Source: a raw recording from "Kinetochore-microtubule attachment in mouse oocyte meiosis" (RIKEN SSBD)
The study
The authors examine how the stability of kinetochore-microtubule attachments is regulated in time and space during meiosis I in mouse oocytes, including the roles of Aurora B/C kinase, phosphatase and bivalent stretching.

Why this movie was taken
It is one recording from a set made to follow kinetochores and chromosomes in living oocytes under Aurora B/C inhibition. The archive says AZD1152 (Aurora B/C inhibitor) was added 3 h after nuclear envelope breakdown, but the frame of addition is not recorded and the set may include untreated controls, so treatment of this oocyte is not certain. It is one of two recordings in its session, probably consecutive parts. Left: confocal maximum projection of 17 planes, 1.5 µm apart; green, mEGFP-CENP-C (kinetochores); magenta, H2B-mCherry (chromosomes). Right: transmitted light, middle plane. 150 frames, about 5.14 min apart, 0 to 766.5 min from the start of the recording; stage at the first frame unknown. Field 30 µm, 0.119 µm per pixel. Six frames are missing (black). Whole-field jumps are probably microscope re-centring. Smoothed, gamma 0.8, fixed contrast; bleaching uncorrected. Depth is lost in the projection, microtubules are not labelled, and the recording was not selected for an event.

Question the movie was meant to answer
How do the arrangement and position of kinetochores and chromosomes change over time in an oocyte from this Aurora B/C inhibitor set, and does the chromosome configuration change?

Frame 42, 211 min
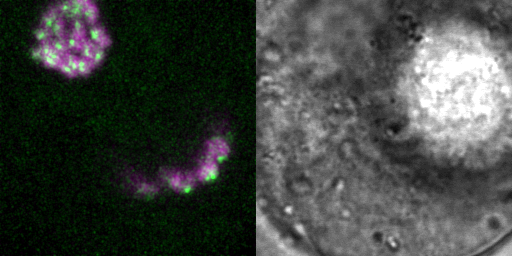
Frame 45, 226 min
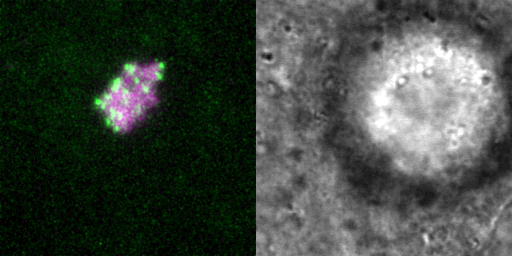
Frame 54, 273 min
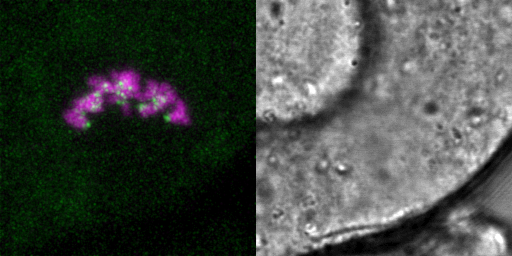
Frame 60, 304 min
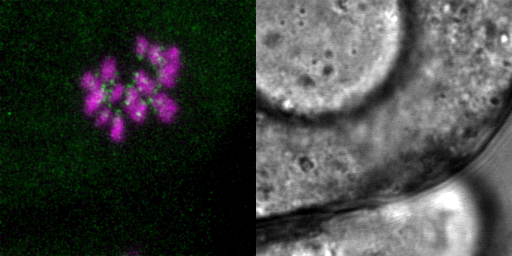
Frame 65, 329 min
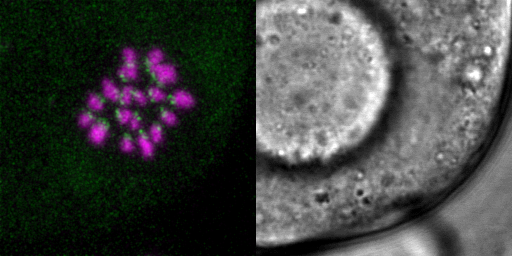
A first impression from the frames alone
Kinetochore side of the chromosome mass appears to flip from the old pole to the cortex-facing clear zone as meiosis II begins. Seen: at 226-247 min CENP-C lies mostly along the edge facing away from where the partner set lay. By 273 min the mass has opened into an arc with CENP-C largely on its concave side, which faces an organelle-poor zone toward the cortex. Established: after anaphase I, kinetochores face their pole, and mouse centromeres lie near one chromosome end. Inference: kinetochores may let go of the old pole and be recaptured by microtubules left between the two sets. The meiosis II spindle would then start from the anaphase midzone remnant rather than from microtubules around the chromatin mass. Rotation of the whole group is the main alternative.

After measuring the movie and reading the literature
Kinetochores swap sides as second meiosis begins
In one mouse egg cell, the chromosome attachment points that faced away from the polar body after the first division came to face toward it over about 50 minutes, at the edges of the group before its centre, so the group probably did not simply turn over.

Untested, first: microtubules are unlabelled, depth is lost, and no second oocyte could be compared. What follows is a description of one oocyte (1 of 1 testable; 0 of 3 other movies can test it), possibly drug-treated.

After anaphase I the partner set moves toward the future polar body with kinetochores leading. The retained set is first nearly face-on, then tilts to edge view. CENP-C lies on its face away from the polar body, as expected of kinetochores that followed the old pole. Local offset from chromatin is -0.29 µm at frame 44 and +0.36 µm at 54. The sign held over twelve settings, and the partner set gave the expected sign. A simpler spot count failed that control and was dropped.

Splitting the plate shows how the change proceeds. The middle half stays far-sided through frame 51 (3 of 12 columns near-side), then reverses by 54 (14 of 16). The end columns are already near-sided in 8 of 10 at frame 48 and 12 of 12 at 51. CENP-C is visible on both edges at 50-51. One flat plate turning as a body should not show opposite signs at ends and centre. Width is weaker evidence: a simulated plate with an 8.5 µm face should widen to about 8.7 µm midway, whereas 4.8-5.8 µm is seen, but a 6.5 µm face would widen only to 6.7. Projection can change the size of the offset and could distort the ends; it explains the centre's reversal less well.

The plate then lengthens from 10 to 16 µm and opens into an arc whose hollow faces the polar body within about 10°. At frames 54-60, 68 of 72 chromosome-object readings have centromeres inward, like the prometaphase I ball in L6 and L14.

Inference: chromosomes turn separately so that centromeres face a microtubule mass on the polar-body side. Fine-textured cytoplasm lies there, but it overlaps other regions. That this mass is the leftover midzone is not tested; newly nucleated microtubules would look alike. Against normality, inward bias persists, weaker, to frame 150 (13 of 16), while published prometaphase II takes 70 ± 20 min.

The nearest paper, PMC6680117, used the same markers and interval and reports parallel poleward movement without a ring; the passages read do not mention a change of face, though its figures were not seen. Searches found no other report. The source abstract concerns meiosis I; its full text was unavailable. Verdict: a sound observation in one oocyte; separate turning is likely, and a midzone origin is unproven.

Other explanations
(1) Rigid 180° turn about the long axis (about 10%). A simulated rigid disc with an 8.5 µm face should reach a minor axis near 8.7 µm midway; observed 4.8-5.8 at 47-53. Against my reading: if the face were only 6.5 µm wide the predicted peak is 6.7, so width alone then discriminates weakly; the face-on sizes at 41-43 are from a mass cut by the frame edge; and the plate did tilt quickly from face-on to edge-on at 43-47. The simulation gives about 1 µm offsets edge-on against 0.4 µm or less observed, so kinetochores are less one-sided than modelled. End-first order is the stronger evidence. 
(2) In-plane rotation (about 5% alone). The normal turns 22° to 90° over 44-54, roughly with the visible cortex; 68° is not 180°, and the offset is measured relative to the normal. 
(3) Projection and bending effects (about 10%): overlap of depths in a tilted, bending plate could alter the size of the offset and the end columns. The centre's reversal from -0.28 to +0.36 over 51-54 is harder to explain this way. 
(4) Abnormal meiosis II from AZD1152, light or overexpression (not exclusive; likely contributes). Inward bias persists to frame 150. Cannot be excluded, so no claim is made about normal oocytes. 
(5) Bleaching/display: CENP-C signal halves between 49 and 51 (332k to 176k), but uniform dimming does not move a centroid.

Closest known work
Nearest: PMC6680117 (passages opened): mouse oocytes, CENP-C-EGFP + H2B-mCherry, every 5 min from anaphase I to metaphase II, 6 oocytes tracked. Same: compact interkinesis mass, individualised chromosomes, syntelic attachments near the poles in early prometaphase II. Different: parallel movement toward the poles, explicitly no equatorial ring. What is left as new: reversal of the centromere-bearing face of the plate, ends before centre; the passages read do not mention it. Its figures and movie were not seen and might show it. 
PMC7253481 (passages opened): a bipolar-shaped MII spindle reforms within 0.1 ± 0.1 h of MII entry; Prc1 at the anaphase I midzone, then central in the MII spindle. No side reversal; its fast bipolarity differs from the long inward arrangement here. 
PMC4418673 (passages opened): in perturbed MI exit a central spindle can persist between oocyte and polar body; no kinetochore-side data. 
PMC7341875 (midzone movement), PMC12457643 (KIF11 in MI), PMC8013787 (nothing relevant): passages opened, none describes it.

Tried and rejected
Spot-side counts and whole-mass centroid along the principal axis: failed the partner-set control; replaced by column-wise offset. An earlier reading that the far-side bias had nearly gone by 47-49: rejected after splitting centre from ends. Axis width as proof against rigid rotation: weakened by simulation with a narrower plate. Texture behind the mass: droplet in the way. L17 as replicate: failed separation. Ring versus dome at 55-59 cannot be decided in projection, so no meiosis II belt is claimed.

